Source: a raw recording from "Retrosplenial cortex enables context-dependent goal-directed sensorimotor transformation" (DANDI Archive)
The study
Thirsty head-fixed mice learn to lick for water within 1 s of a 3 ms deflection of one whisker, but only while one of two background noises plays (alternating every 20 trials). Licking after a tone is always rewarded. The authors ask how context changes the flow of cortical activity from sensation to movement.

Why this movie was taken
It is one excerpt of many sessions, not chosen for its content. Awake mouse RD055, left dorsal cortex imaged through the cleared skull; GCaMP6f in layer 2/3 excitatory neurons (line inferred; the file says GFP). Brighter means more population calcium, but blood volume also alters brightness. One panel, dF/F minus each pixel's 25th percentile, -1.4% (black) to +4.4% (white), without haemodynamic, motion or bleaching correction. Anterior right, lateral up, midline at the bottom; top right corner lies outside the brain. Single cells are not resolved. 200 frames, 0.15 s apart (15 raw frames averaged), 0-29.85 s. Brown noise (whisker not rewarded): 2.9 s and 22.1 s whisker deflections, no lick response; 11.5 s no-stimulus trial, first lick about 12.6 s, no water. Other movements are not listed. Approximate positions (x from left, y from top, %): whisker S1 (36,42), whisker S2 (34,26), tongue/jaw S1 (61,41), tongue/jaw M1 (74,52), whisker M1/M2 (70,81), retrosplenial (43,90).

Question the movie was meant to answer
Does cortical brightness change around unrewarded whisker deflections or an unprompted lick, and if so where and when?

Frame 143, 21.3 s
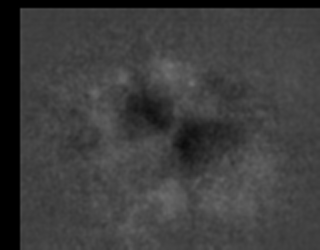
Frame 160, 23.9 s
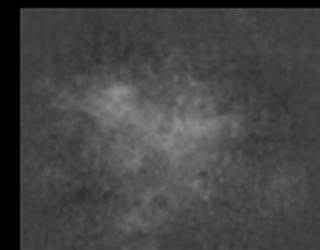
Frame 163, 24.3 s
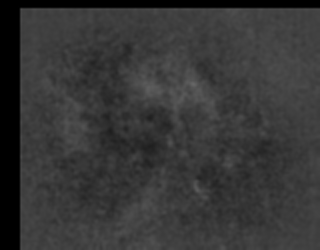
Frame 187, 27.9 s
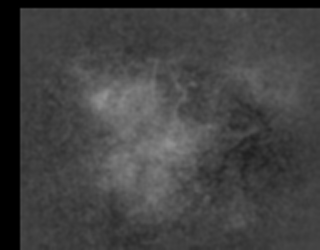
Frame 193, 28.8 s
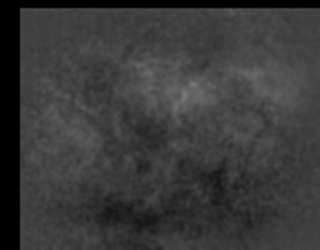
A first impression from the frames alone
One small cortical patch is repeatedly the last to recover. Seen: nearly the same patch stays dark when its surroundings return at 21.3 s, is still low at 22.1 and 22.9 s, is a sharp core at 26.4 s, shrinks at 27.2 s, is among the deepest places at 28.9 s and lags again at 29.9 s. Its anterior side follows the vessel. A darker patch beside that vessel is also visible at 2.1-2.5 s, when the vessel is dilated. Inference: it could be a functional module with its own thalamic drive or stronger inhibition, such as a separate face or whisker representation or a dysgranular zone, or the territory of one arteriole. Recurrence in place under different global states makes chance less likely.

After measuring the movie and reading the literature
Two lingering dark patches, no proven slow-recovering spot
A small area of one mouse's touch cortex looked darker than its surroundings in two clear episodes within 30 seconds, but over all 10 measured lulls it was strongly behind in only 2, so it was not shown to be a place that is always last to recover.

The decisive tests the claim needs, a whole-session map of recovery order, a reflectance measurement and a somatotopic map, cannot be run on these clips. The test that can be run came out against it: over 10 lulls in this movie the patch is strongly behind in 2, and in the same mouse's other session in 1 of 11. Maps of recovery time do not resemble each other between lulls (mean correlation -0.003).

Something is there. At 21.3-21.6 s a dark core remains just in front of whisker S1 while the cortex brightens, together with a second, nearly equal core more anteriorly. At 26.4 s an overlapping dark area (Dice 0.67) stands out, edged by a vessel. But the patch had returned to the level of its ring at 25.5 s before it dimmed again, so the second episode is a fresh dip and not a delayed recovery. Of the seven listed times, two are clear, two are weak and do not clearly survive drift removal, and three are not confirmed. At 2.1 s only the vessel is dark.

Recurrence in place does not settle it. This site does lead its own movie after 21 s (25 frames against 16 elsewhere), which is in its favour. Yet the busiest site in a 58-frame window reaches 29 frames in this movie and 27, 23, 31, 45 and 31 in the other five, two of them GFP controls.

The null result has limits. With lull times fixed, an imposed 0.3 s delay moves the average rank clearly (0.47 to 0.26) but puts only 3 of 10 lulls in the lowest tenth; 0.15 s is barely visible. A small or state-specific delay could be missed.

The source of the dips is not tested. Compared like for like, the patch contrast changes by up to 0.40% per frame and the vessel by 0.28% or 0.12%; GFP movies change less at this position but as much or more at some other sites. A dark patch beside a bright vessel speaks against simple shared blood volume, yet vessel and patch signals are related in time.

Processing can contribute: no haemodynamic correction, a per-pixel 25th-percentile offset and slow drift all favour late darkness; 15-frame averaging limits timing to 0.15 s; and a 30 s excerpt with frames picked by eye favours coincidence.

Best reading: ordinary uneven spontaneous activity (about 70%). Locally restricted slow activity is known (PMC5401891, PMC10015011). The source-paper passages read do not treat lulls. What is left as new is two dips at one site in one clip.

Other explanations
1. Fixed functional module (own thalamic drive, stronger inhibition, separate body representation): about 10%. For: Dice 0.67 between the two clear episodes; a local zone co-fluctuates in every part of the clip (weak, since a seed map peaks at its seed). Against: 2 of 10 and 1 of 11 lulls. Somatotopic maps, whole-session averaging: not available.
2. Blood-volume territory of one vessel: about 12% as main cause. For: one edge follows the vessel; patch contrast and vessel brightness are anticorrelated (-0.46 at zero lag, -0.58 at 0.3 s with vessel trailing, vessel mask B; -0.19 and -0.40, strongest -0.50 at 0.6 s, mask A); GFP movies have recurring dark spots too; the vessel's own fastest step (0.28%) is not far below the patch's (0.40%). Against: a dark patch beside a bright, low-absorption vessel at 26.4 s is opposite to a shared volume rise; GFP steps at this position are smaller. No reflectance, so not decided.
3. Display and drift: about 6% as main cause, but a contributor; the two weak episodes do not clearly survive drift removal.
4. Movement-related suppression of part of S1: about 2%, not testable (movements not listed).

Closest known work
Nearest opened: PMC5401891 (passages), voltage imaging of mouse L2/3 cells; slow waves form recurring motifs and, per its introduction, may be locally restricted while neighbours are in another state. Same: uneven slow activity over dorsal cortex. Differs: mostly sedated, active waves, no recovery-order map. Left as new: only the two dips at this site in one clip.
PMC10015011 (opened, passages): awake mouse cortex has more local sources, sinks and saddles. Same: awake local asynchrony. Differs: no lagging patch.
PMC12119086 (opened, passages): GFP signals show spatially uneven haemodynamic occlusion linked to vessel size. Same: the confound. Differs: no lulls.
PMC7835516 (abstract only): in rat burst suppression, activity first emerges at a variable focus. Differs: anaesthesia, species.
PMC4686423 (abstract only): thalamic reticular nucleus can induce local slow waves. A possible mechanism, untested here.
PMC13313688 (opened): source paper, not treated.

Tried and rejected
Latency maps over lulls: no repeat, but the 1.8 s window saturates in some. Deficit at half-recovery in six movies: no repeat. The first positive control in a check re-detected lulls after injection (8 instead of 10), so it was not paired; replaced by a paired control with fixed lull times and delays of 0.15, 0.30 and 0.45 s. The first speed comparison (0.97% raw patch step vs vessel contrast) was unlike for unlike and is withdrawn; like for like it is 0.40 vs 0.28 and 0.12. Seed maps and hot-spot counts do not decide. A check was empty. Not possible here: whole-session lull average, reflectance, somatotopic map.

